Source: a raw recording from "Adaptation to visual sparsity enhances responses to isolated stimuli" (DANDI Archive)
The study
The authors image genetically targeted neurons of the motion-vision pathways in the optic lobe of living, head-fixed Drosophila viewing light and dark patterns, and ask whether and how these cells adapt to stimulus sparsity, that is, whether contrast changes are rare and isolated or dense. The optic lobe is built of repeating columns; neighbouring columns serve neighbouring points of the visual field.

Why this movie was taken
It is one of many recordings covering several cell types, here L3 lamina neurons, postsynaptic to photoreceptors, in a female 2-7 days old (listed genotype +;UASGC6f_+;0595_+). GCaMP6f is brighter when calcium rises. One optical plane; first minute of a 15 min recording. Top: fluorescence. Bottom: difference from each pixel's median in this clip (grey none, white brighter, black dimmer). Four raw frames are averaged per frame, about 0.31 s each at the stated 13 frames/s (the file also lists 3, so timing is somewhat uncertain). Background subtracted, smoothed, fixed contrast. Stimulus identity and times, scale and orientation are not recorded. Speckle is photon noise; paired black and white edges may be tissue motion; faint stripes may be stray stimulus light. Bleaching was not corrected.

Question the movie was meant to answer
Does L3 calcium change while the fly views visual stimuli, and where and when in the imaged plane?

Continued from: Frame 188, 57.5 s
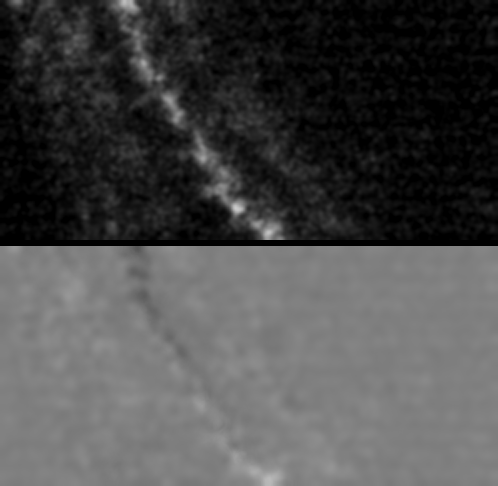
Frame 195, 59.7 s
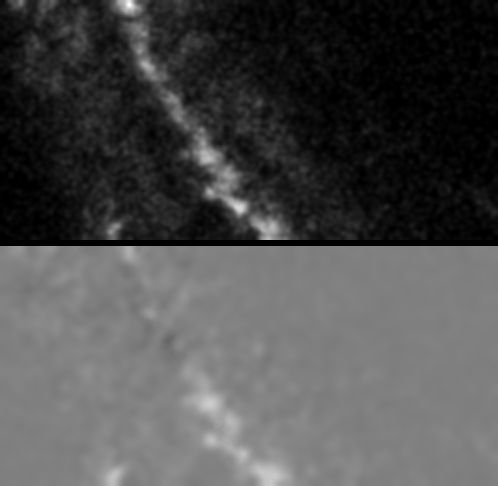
The L3 terminals first finish the last wave, then the half on the cluster side regains calcium and holds it instead of passing it on. GCaMP6f is at or below its clip median along most of the row by 57.8 s. At 58.2 s it rises together from the middle terminals through the compact swelling and cluster, the middle terminals strengthening to 59.4 s, and is still high at 59.7 s. The opposite half stays low beyond the same mid-row boundary, though its outermost terminals brighten slightly from 59.1 s.

Sustained local dimming would fit: with less histamine, L3 stays depolarized and calcium channels keep admitting calcium, as expected of luminance-sensitive cells. The earlier waves were each over in about a second.

The terminals involved, the separate process and the brief brightening of the haze closely resemble the response to each dimming during the flashes of the first 18 s. A lasting plane shift is therefore less likely, although a distant patch beyond the haze also appears. Stray light is at its strongest near 58.5 s, however, so the display cannot simply have gone dark. A bright area near these columns' dark one is possible, but the movie cannot show it.

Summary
L3 neurons carry photoreceptor output, column by column, into the medulla. In published work, light-driven histamine release inhibits them; dimming relieves this, depolarizes L3 and admits calcium into its terminals. Here GCaMP6f reports calcium along a probable row of these terminals.

Calcium rose to a peak near 0.6-0.9 s, then declined slowly while stray light stayed weak. From about 4 to 18 s the cluster half pulsed seven times with a 2 s cycle, gaining calcium as stray light dimmed and losing it as it brightened. The end cluster stayed raised in steady dimness to 21.2 s, then fell when light stepped up. Four brief waves followed. At 27.1-28.0 and 56.3-57.5 s they travelled toward the end cluster; at 39.7-40.9 and 46.8-48.0 s away from it. The first and second crossed in about 0.3 s, the others in 0.8-1.0 s. Dark features sweeping successive columns would explain them. From 58.2 s the cluster half stayed raised, which fits sustained local dimming.

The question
Yes. L3 terminal calcium changes, and in the first 21 s it follows the light. The cluster's pulses share the period of stray display light and run opposite to it (r about -0.65 during the pulses), and another fly's ON-pathway Tm3 cells pulse at the bright phases at the same clip times. The cluster half carries this response; the opposite half hardly does. The waves show that columns also act in order, in both directions, while the beads keep their places. Movement and bleaching explain neither well: the cluster's floor is the same at 22-27 and 51-56 s.

The movie does not show what the display presented. Stray light is an indirect guide, the wave stimuli are inferred, and adaptation to sparsity is not tested. If 3 frames/s is correct, all intervals would be about four times longer.

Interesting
1. Neurites beside the row lead it by about 0.1-0.3 s in three of the four waves, whichever way they travel, but not at 40 s. During the flashes they also peak early and decay sooner. A faster cell type may be labelled, or another compartment of L3. Confidence is low to moderate. Faster imaging with single-cell labelling would test it.

2. A mid-row boundary separates the responding half from terminals that stay flat or, in the short run beside it, brighten with light. The same boundary returns at 56.6 and 58.2-59.7 s, yet waves cross it. Columns outside the flashed area with an opposing surround, or a different cell type, could explain the inversion. Confidence is moderate for the inversion and low for the cause. Receptive-field mapping would tell.

3. The cluster's swing shrinks by roughly a third over seven flashes, and its calcium declines during the opening dim period, while later waves remain large. L3 may adapt partly to repeated or lasting darkness. Confidence is low, because early bleaching is not excluded. Repeated identical flashes after long rests, with a calcium-insensitive fluorophore, would distinguish these.

